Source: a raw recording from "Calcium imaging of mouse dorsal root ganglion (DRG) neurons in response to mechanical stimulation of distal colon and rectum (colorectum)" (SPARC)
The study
The authors image mouse dorsal root ganglia (T12 to S1), ex vivo and still connected to the distal colon and rectum, to characterise how colorectal sensory neurons respond to mechanical and chemical stimuli and where those neurons lie.

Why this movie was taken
It is one of many recordings of ganglia under distension, mucosal shear or chemicals, not chosen for what it shows. L5 ganglion, female mouse, 19.5 weeks, zymosan group (not explained in the record). Stimulus, read from the file name: fluid flow along the colorectal lining; onset not recorded. VGLUT2 sensory neurons express the calcium sensor GCaMP6f (brighter when calcium rises); only a small share of a ganglion's neurons serve the colon. Widefield. Top: fluorescence, reduced in size. Bottom: same field, aligned and lightly smoothed, each spot's rise over baseline relative to its surroundings (black none, white 4%, fixed for the movie). It hides field-wide changes; focus shifts, movement or debris can light it up, and rings or crescents are probably dust. 175 frames, 0 to 34.8 s, one in 12 of 2100 kept, so brief events can be missed. The record's frame rate and pixel size do not fit this file; scale unknown.

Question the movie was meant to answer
Does any neuron in this ganglion change its calcium signal during the recording with mucosal shear, and if so where and when?

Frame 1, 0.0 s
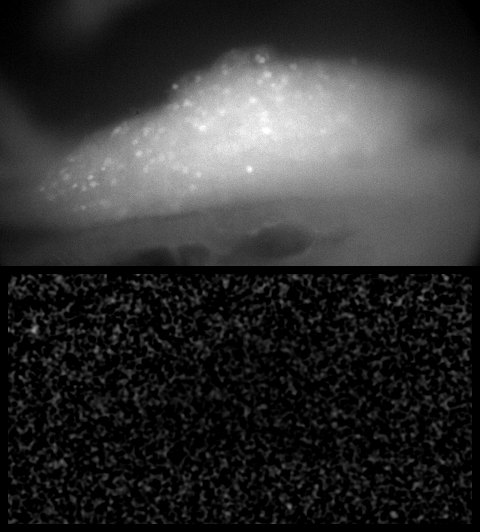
The L5 dorsal root ganglion houses the cell bodies of sensory neurons, each sending one axon branch to peripheral tissue and another to the spinal cord. A few of these neurons should have endings in the distal colon and rectum, still attached here. When flow shears the lining, mechanically gated channels in sensitive endings can depolarise them, either directly or through signals from the epithelium. Spikes then travel up the axon, and if they invade the soma, voltage-gated calcium channels open and GCaMP6f brightens, typically rising within a fraction of a second and fading more slowly. The experiment asks which somata, if any, do this; zymosan, a yeast cell-wall preparation, is often used elsewhere to sensitise colorectal afferents.

At this moment the ganglion appears quiet. Dozens of somata stand out, densest toward the tapered end and along the upper margin, over a diffuse glow probably from out-of-focus neurons and fibres. Their brightness alone does not mean firing, because resting calcium, sensor level and depth all contribute. The change map shows only fine noise over the ganglion; its one brighter speck lies outside the tissue, so it is unlikely to be a neuron. Whether flow has begun is unknown.

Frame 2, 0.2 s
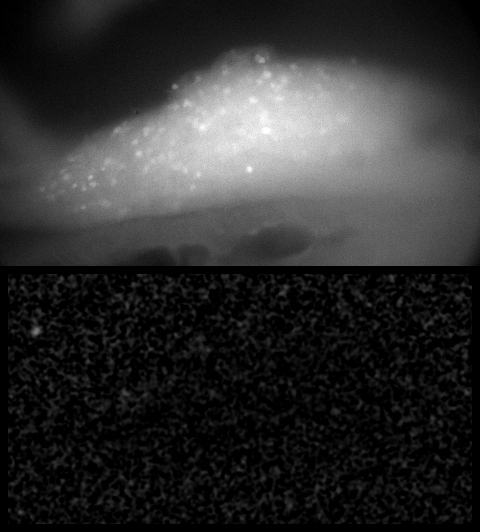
The ganglion's neurons still show no calcium response. The same somata keep the same relative brightness, and none rises clearly above the noise in the change map. Because GCaMP6f can report a spike burst within a fraction of a second, this argues against strong, widespread firing at this moment. It can't exclude single spikes. Widefield imaging of similar preparations at 100 frames per second resolved single electrically evoked spikes in ganglion somata (PMC6513768), but the sparse samples and faint contrast here could miss them, and the map removes any rise shared by the whole field.

A very faint patch lies near a few somata on the upper margin of the tapered half, but it is hardly above the background flicker, so I would not call it activity yet. The speck outside the ganglion persists in nearly the same place, over dark surroundings without visible somata, so it is still more likely debris than a neuron. With flow onset unknown, this quiet may be pre-stimulus rest or simply the absence of shear-sensitive cells firing.

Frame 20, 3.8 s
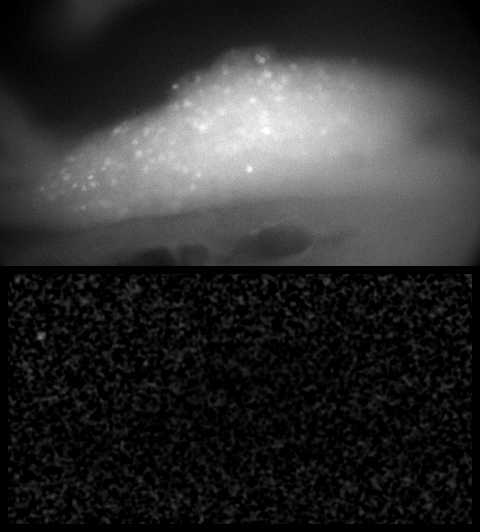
The ganglion's neurons stay quiet for nearly four seconds. The same somata hold their relative brightness, and none lights up as a compact, cell-sized spot that persists from one sampled moment to the next. A soma invaded by a sustained spike train would probably build up calcium and stay bright through several of these samples, so sustained strong firing in the visible cells is unlikely. A brief, weak transient could still be lost in the noise or fall between samples.

The faint patch near the upper margin of the tapered half has sunk back into the background, which supports reading it as flicker. The speck outside the ganglion has crept a short way toward the tissue. A soma anchored among glia and fibres would not travel alone while its neighbours stay put, so this is probably drifting debris. Either flow has not started, or it has not yet driven any visible neuron enough to detect.

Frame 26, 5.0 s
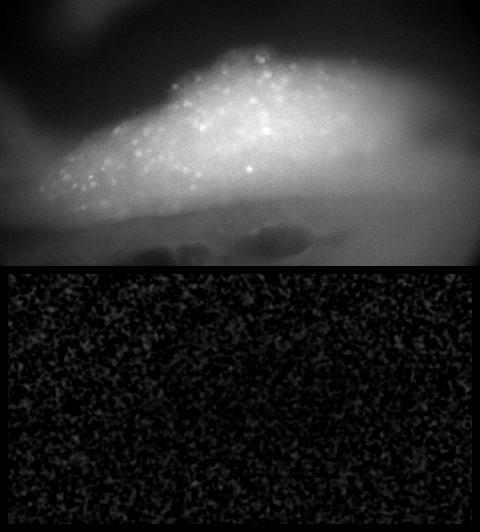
The ganglion's neurons remain quiet through 5.0 s. No soma, whether in the tapered end or along the upper margin, rises above the noise as a lasting, cell-sized spot, so no visible neuron shows the calcium build-up expected from sustained firing. If flow is already running, colorectal afferents here are either not recruited or are firing too sparsely to load their somata detectably. Silence in most cells would be unsurprising even during effective shear, because few L5 neurons serve the colon and fewer still are likely to be shear-sensitive.

The only change is outside the ganglion, where the speck smears at 4.8 s and is gone by 5.0 s. Somatic GCaMP6f signals usually decay over several hundred milliseconds or more in a fixed, cell-shaped outline. The late smearing, abrupt loss and earlier creep therefore fit debris leaving the focal plane better than a neuron recovering from activity.

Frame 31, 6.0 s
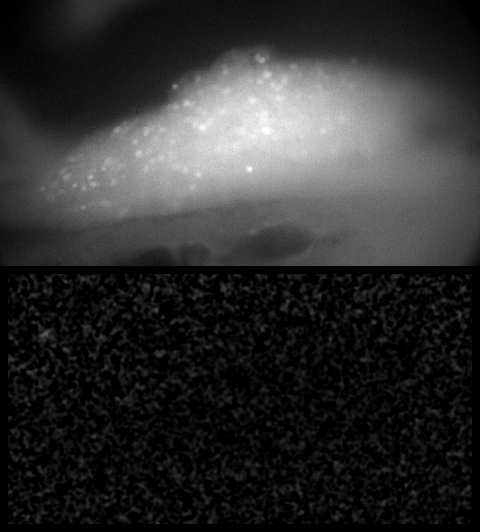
The ganglion's neurons stay silent through 6.0 s. The somata of the tapered end, the upper margin and the isolated bright cell near the lower edge keep their relative brightness, and none shows a lasting rise in the change map. If shear is already acting on the mucosa, it is not driving any visible soma to a detectable calcium load. Flow that has not started, or colonic neurons too few, too deep or too sparsely active to detect, would look the same.

The patch outside the ganglion comes back where the earlier speck was lost: weak at 5.4 s, clearest at 5.6 to 5.8 s and only slightly dimmer at 6.0 s. A rise over several hundred milliseconds could pass for a GCaMP6f transient, so timing alone does not rule out a neuron. But it lies in the dark space off the upper flank of the tapered end, where no soma is visible, and its outline changes as it shifts slightly toward the ganglion. It is probably the same particle drifting back into focus.

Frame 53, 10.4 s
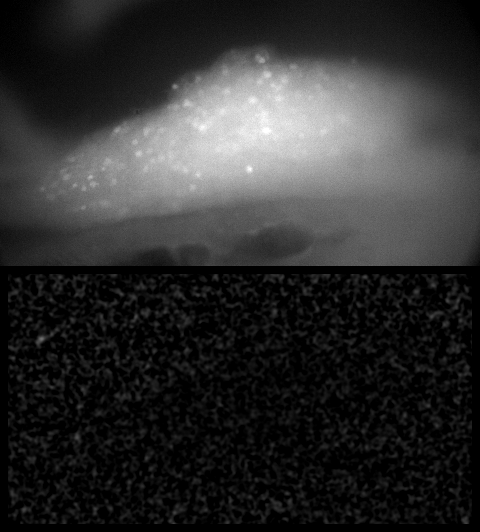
The ganglion's neurons give no convincing calcium response through 10.4 s. The somata of the tapered end, upper margin and lower edge keep their relative brightness. The one place to watch is among the clustered small somata of the tapered end, where a faint, roughly cell-sized spot appears at 10.2 to 10.4 s. A soma just beginning to load calcium could look like this, but the spot barely clears the flicker and is absent at 9.6 s, so only its persistence, growth or return would make it a response.

The patch in the dark space outside the ganglion continues through almost the whole interval, shifting a little back and forth and changing outline. That duration would suit a neuron firing continuously, but no soma is visible there and an anchored cell should keep its shape, so debris hovering near focus remains more likely. Nothing yet indicates whether shear has begun.

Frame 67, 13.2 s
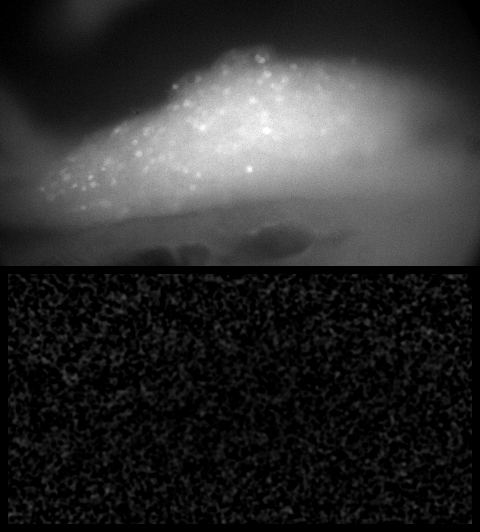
The ganglion's neurons remain without a convincing calcium response through 13.2 s. The candidate soma in the tapered end does not develop: its faint spot sinks into the flicker within about half a second and does not return by 13.2 s. A small spike burst would leave a GCaMP6f signal that fades over several hundred milliseconds, so this brief fade neither proves nor excludes one. A single appearance so close to the noise can't be called activity unless the same spot brightens again. The other visible somata keep their relative brightness, so shear, if it is running, has not recruited any of them to sustained firing.

The patch in the dark space outside the ganglion weakens and changes outline, is still visible at 12.8 s and is lost in the noise by 13.2 s. With no soma there, and no steady outline or smooth decay, it still fits debris drifting out of focus better than a neuron falling silent.

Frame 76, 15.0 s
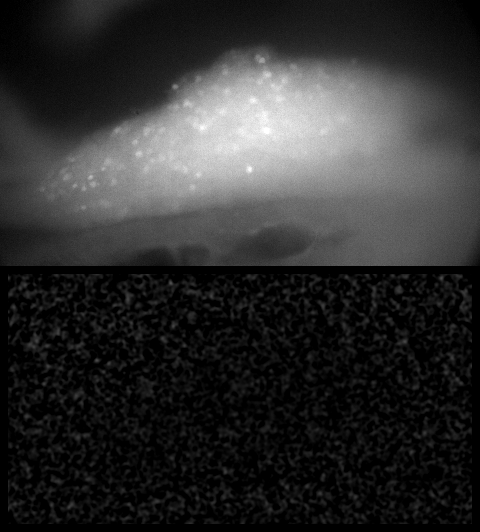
One small neuron in the tapered end may be firing weakly and intermittently. Between 13.2 and 15.0 s a faint, cell-sized spot brightens at 14.2 to 14.4 s in the same place as the spot at 10.4 s, slightly stronger than before, then sinks toward the flicker by 14.6 s. Random noise seldom picks the same place twice, and drifting debris would not keep station among the somata, so short spike bursts in a dim or slightly out-of-focus cell are plausible, though each rise alone barely clears the background. Somata along the upper margin and near the lower edge keep their relative brightness. Any other shear-sensitive neurons in view are therefore not yet stimulated or fire too little to load their somata measurably, and without a flow onset the movie can't separate these.

The patch in the dark space off the upper flank of the tapered end shows weak, changeable traces at 13.6 to 13.8 s, 14.4 s and 15.0 s. With no visible soma or fixed outline, they still suggest drifting debris or noise.

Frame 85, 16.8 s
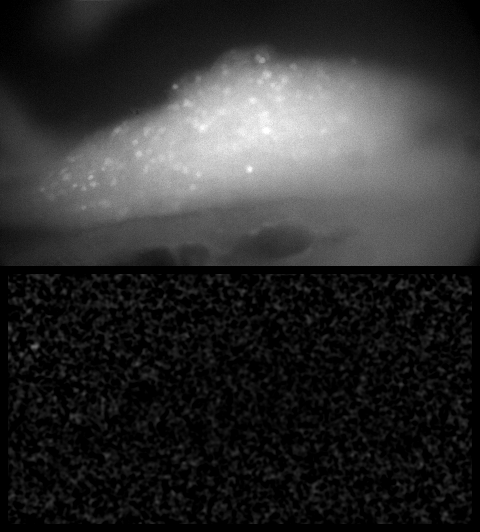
One neuron in the lower part of the ganglion's tapered half may have produced a brief, weak calcium rise, the best candidate so far. A compact spot, absent at 15.2 s, appears at 15.6 s, stays in place and weakens through 16.0 and 16.2 s, then is lost in the flicker by 16.4 s. A fast rise and slower fade over several hundred milliseconds is what a short spike burst would leave in GCaMP6f, and the fixed position inside the tissue fits an anchored cell better than drifting debris.

The rise is small and no bright soma stands out there, so the source could be a dim or deeper neuron; noise or a slight focus shift remains possible. A single transient could be spontaneous, and without a flow onset it can't be tied to shear. The other visible somata stay quiet, while the changeable patch beyond the ganglion returns intermittently, still more likely debris.

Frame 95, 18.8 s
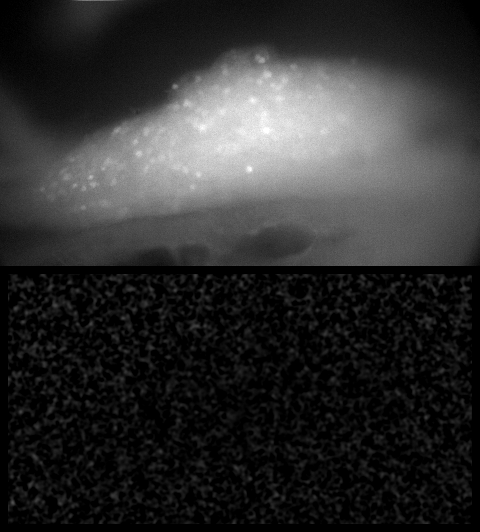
The ganglion's neurons stay without a detectable calcium response from 16.8 to 18.8 s. The candidate neuron in the lower part of the tapered half does not brighten again, and no other soma shows a rise that persists above the flicker. That single weak transient therefore remains unconfirmed. Repeated bursts from continuing drive would have strengthened it, but a rapidly adapting afferent can fire briefly at stimulus onset and then fall silent, and an isolated spontaneous burst or noise would leave the same record.

The patch beyond the ganglion now gives better evidence of its nature. It is compact at 16.8 s, spreads into a faint ring at 17.2 s, stays diffuse, tightens again at 18.2 s and is lost by 18.8 s. Calcium entry would change a soma's brightness, not swap its outline between spot and ring, so this is probably a particle bobbing through focus rather than a neuron.

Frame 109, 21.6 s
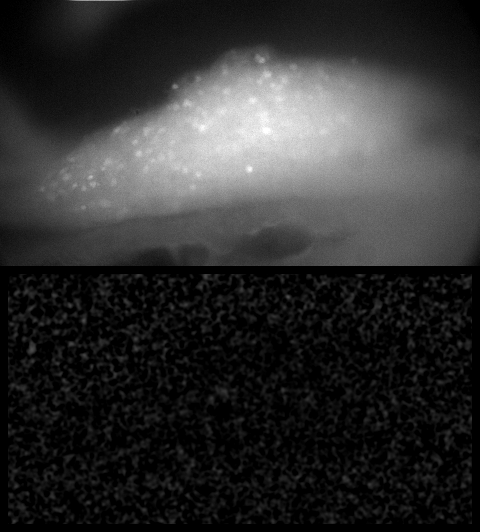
The ganglion's neurons still show no convincing calcium response through 21.6 s. The candidate neuron in the lower tapered half stays at baseline, now more than five seconds after its single weak rise, so nothing suggests ongoing or repetitive drive to that cell. A faint, broad brightening appears at 21.6 s among somata in the middle of the ganglion. It barely exceeds the flicker and lacks a cell-sized outline, so it could be out-of-focus signal from a deeper neuron just starting to load calcium, but is more likely noise unless it persists.

The patch in the dark space off the upper flank of the tapered end comes back: diffuse at 19.2 s, compact at 19.8 s, weaker at 20.2 s, lost by 20.6 s, then faint again from 21.2 s. A neuron bursting on and off could give that rhythm, but no soma is visible there and the outline keeps changing, so a particle moving through focus remains the better explanation.

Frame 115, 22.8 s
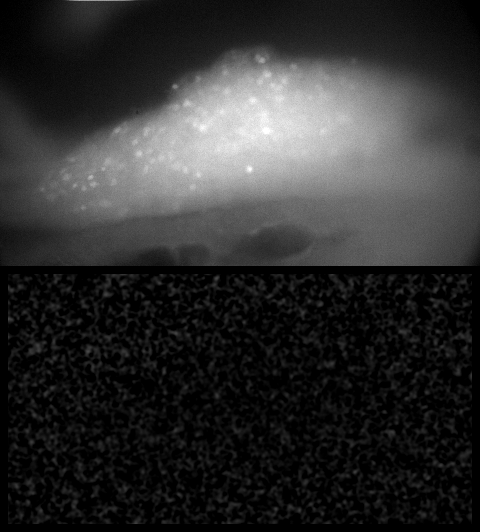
The ganglion's neurons again give no convincing calcium response through 22.8 s. The faint, broad brightening among the mid-ganglion somata may linger at 21.8 s but is lost in the flicker by 22.0 s. A deep neuron loading calcium during a spike train should have grown or faded smoothly over several samples, so this was probably noise, although a very small out-of-focus transient can't be excluded. The candidate neuron in the lower tapered half stays at baseline. If shear is running, it is still not driving detectable sustained firing in any visible soma.

The patch in the dark space off the upper flank of the tapered end stays compact to about 22.0 s, then loosens into a diffuse, changing cluster that is barely above the flicker by 22.8 s. An anchored soma would dim within a constant outline as calcium is cleared, so this spreading again fits a particle leaving focus.

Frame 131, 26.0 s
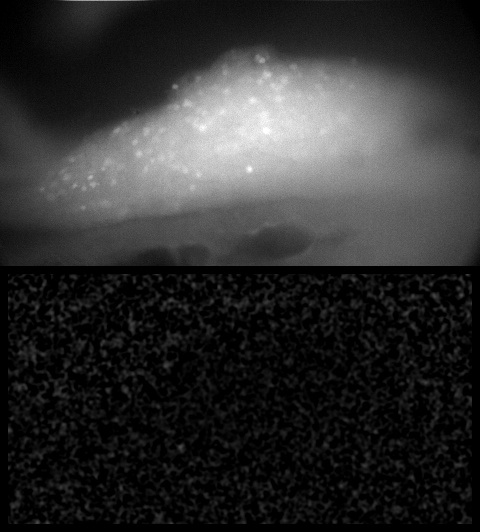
No neuron gives a convincing calcium response between 22.8 and 26.0 s, though one place in the lower part of the tapered half is slightly raised. A faint, compact spot appears there at 23.4 s, weakens by 24.2 s and peaks again at 25.8 to 26.0 s. It is not the candidate neuron from 15.6 s, which lies roughly three soma widths away and stays at baseline, so it does not confirm that cell. Between its two weak peaks the spot remains a little above its level early in the recording instead of clearing fully, having crept up slowly since about 16 s. Separate spike bursts should each rise within a fraction of a second and decay, so a slow calcium gain in a dim or deeper neuron, or a gradual change in focus, fits better than distinct bursts.

Without a flow onset, even a genuine rise could be either a weak shear response or spontaneous. No other soma shows a lasting rise; hints near the upper margin at 25.4 and 26.0 s are no stronger than flicker. The patch beyond the ganglion returns weakly at 25.0 s, still probably debris.

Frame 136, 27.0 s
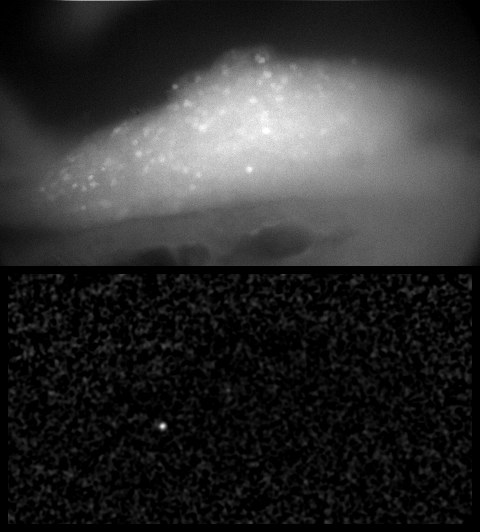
One neuron in the tapered half of the ganglion now gives the first clear calcium response of the recording. Its soma is at baseline at 26.2 s, rises faintly at 26.4 s, and brightens at each sample to 27.0 s, when it is near the top of the map's range and also stands out in the fluorescence. The fixed, compact rise matches a visible soma while its neighbours stay steady, so debris or a focus shift is unlikely. A climb lasting about 0.6 s suggests a train of spikes invading the soma, each adding calcium faster than it is cleared.

This is not the weak candidate of 26.0 s, which lies slightly deeper into the ganglion and fades as this cell rises. A faint, diffuse brightening in mid-ganglion at 26.8 to 27.0 s could be a deeper neuron, but barely clears the flicker. Shear may be driving the responding cell, but without a flow onset, spontaneous firing can't be excluded.

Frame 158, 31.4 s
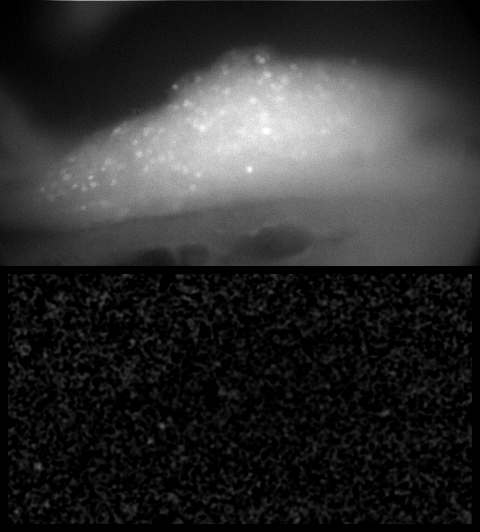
The first responding neuron has stopped firing, or slowed sharply, and is clearing its calcium. Its soma peaks around 27.4 s and stays high to 28.4 s, as expected if continuing spikes admit calcium about as fast as pumps and buffers remove it. It then fades in place, distinctly weaker by 29.2 s, about half its plateau by 29.8 s and barely above the flicker at 31.4 s. This decay within a fixed outline strengthens the reading of a spike train. Firing may have ended through adaptation or because the drive stopped.

A second neuron probably responds at the extreme tip of the tapered end. A faint rise at 27.2 to 27.6 s is followed by a clear one, distinct by 28.4 s, strongest at 29.0 s, weak at 30.0 s and near the noise by 30.6 s, with a faint return from 31.0 s that could be another burst. It keeps one position, unlike the drifting patch, but no distinct bright soma marks it, so the cell is less certain. The second cell's first rise begins within about a second of the first cell's onset, which suggests a shared stimulus such as shear but doesn't prove one.

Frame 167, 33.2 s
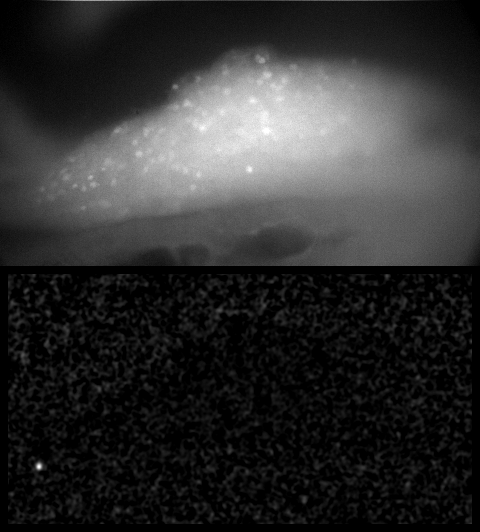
The neuron at the extreme tip of the tapered end fires again, more strongly, and now counts as a clear second responder. Its soma is faint at 31.4 to 31.6 s, bright by 32.0 s, and stays near the top of the map's range through 33.2 s in one compact, fixed outline. A rise within about 0.4 s followed by a plateau of more than a second suggests a sustained spike train, with calcium entry roughly matching clearance, although the map saturates at 32.6 to 33.0 s and hides small changes there. The repeated return to one place makes drifting debris unlikely. The soma is dim at rest, which explains my earlier uncertainty. It may hold little sensor, have low resting calcium or lie out of focus, so a dim cell should not be assumed unresponsive.

Two weak signals in the tapered half, near the first responder and the earlier candidate, sink to the noise, one leaving a trace to about 32.8 s. Such separate timing suggests each afferent has its own drive or adaptation. Shear remains plausible but unproven.

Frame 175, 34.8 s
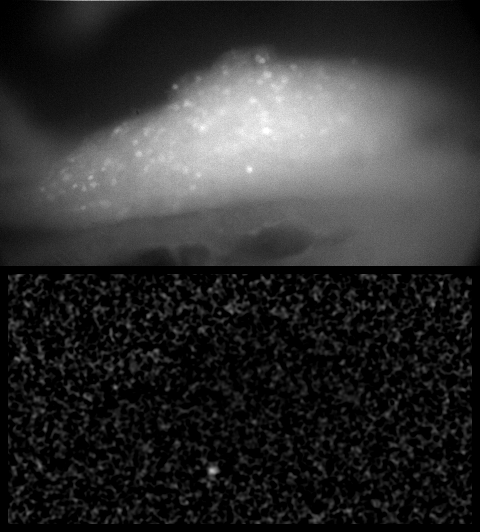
A third neuron probably begins to fire at the lower margin of the ganglion while the neuron at the tapered tip is still active. The new signal is barely there at 33.4 s, distinct by 33.8 s, and still climbing slightly when the recording ends at 34.8 s. Its climb over about a second, in one fixed place, suggests calcium accumulating during a spike train. Its outline covers about twice the area of the first two responders, with no distinct resting soma, which suggests a dim or deeper cell. The tip neuron fades only partly from 33.2 s, brightens slightly at 34.4 s and remains clear at 34.6 s; only in the last, noisier map does it sink toward the background, so its firing has slowed but not evidently stopped. The first responder's soma also shows a weak rise from 34.2 s, possibly renewed firing.

So the answer is yes: two neurons respond clearly and a third probably does, all after about 26 s, with only weak candidates before. This late, staggered cluster fits shear recruiting a few afferents with different thresholds and adaptation, but without a recorded flow onset, spontaneous firing remains possible.

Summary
L5 sensory neurons connect the periphery to the spinal cord, and a few should serve the colorectum. When flow shears the lining, sensitive endings can depolarise. Spikes that invade the soma open calcium channels, and GCaMP6f brightens until pumps and buffers clear the calcium.

For about 26 s no neuron responded strongly. Two weak candidates stand out: a spot in the lower tapered half (15.6 to 16.2 s) and one among the small somata of the tapered end (10.4 s, again at 14.2 to 14.4 s). Both places light up strongly in a distension recording of this ganglion, so each probably holds a neuron. A patch outside the ganglion changed shape and drifted steadily while the tissue stayed still, so it was probably debris.

One soma in the tapered half then brightened from 26.4 s, peaked around 27.4 s, stayed high to 28.4 s and faded almost to baseline by 31.4 s, as expected from a spike train that ends. A neuron at the tapered tip rose faintly at 27.2 s, clearly at 28.4 to 29.4 s and most strongly at 32.0 to 33.2 s, and was still raised at 34.6 s. A third signal at the lower margin appeared at 33.4 to 33.8 s and was still bright at the end. Most visible somata stayed quiet throughout.

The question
Yes, calcium changes in at least two neurons: one in the tapered half (26.4 to about 31 s, peak near 27.4 s) and one at the extreme tip (from about 27.2 s, strongest at 32.0 to 33.2 s). The lower-margin signal (33.4 to 34.8 s) is a possible third. It is compact and stays put, but it lies at the dim tissue edge with no distinct soma and the recording ends before it decays, so I hold it less firmly.

The movie answers where and when fairly clearly, but whether shear caused the responses only partly. Flow onset is unrecorded, spontaneous firing remains possible, and weak or brief events could be missed. In an earlier study of this preparation, only 7 of 791 colorectal afferents lay in L5, and all seven were high-threshold distension-sensitive cells, a class that did not include shear responders (PMC6513768), so shear responses here would be unusual.

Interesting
1. The tip neuron rose at least three times, each rise stronger than the last, while the first responder was fading. This could reflect sensitisation, changing flow, different thresholds or spontaneous bursting. I am fairly sure of the rises, but not of the cause. Repeated, time-stamped flow steps with no-flow controls would separate these.

2. The tip neuron was dim at rest. Low resting calcium, little sensor or greater depth could explain this, and selecting cells by resting brightness could miss responders. I am moderately sure of the dimness, but one cell shows no general rule. Confocal imaging, followed by high-potassium depolarisation to reveal all viable neurons, would test it.

3. The first responder's position also lights up in a second shear recording of this ganglion (about 17 to 34 s) and in two distension recordings (about 8.5 s, and 15 to 19 s). It could be one afferent sensitive to both stimuli, or a cell that fires spontaneously; other cells in one distension recording are already active in its first seconds. I am fairly sure the position repeats, but its identity across focal planes is inferred. No-flow recordings and retrograde tracing from the colon would distinguish these, with all 2100 frames used to time onsets.

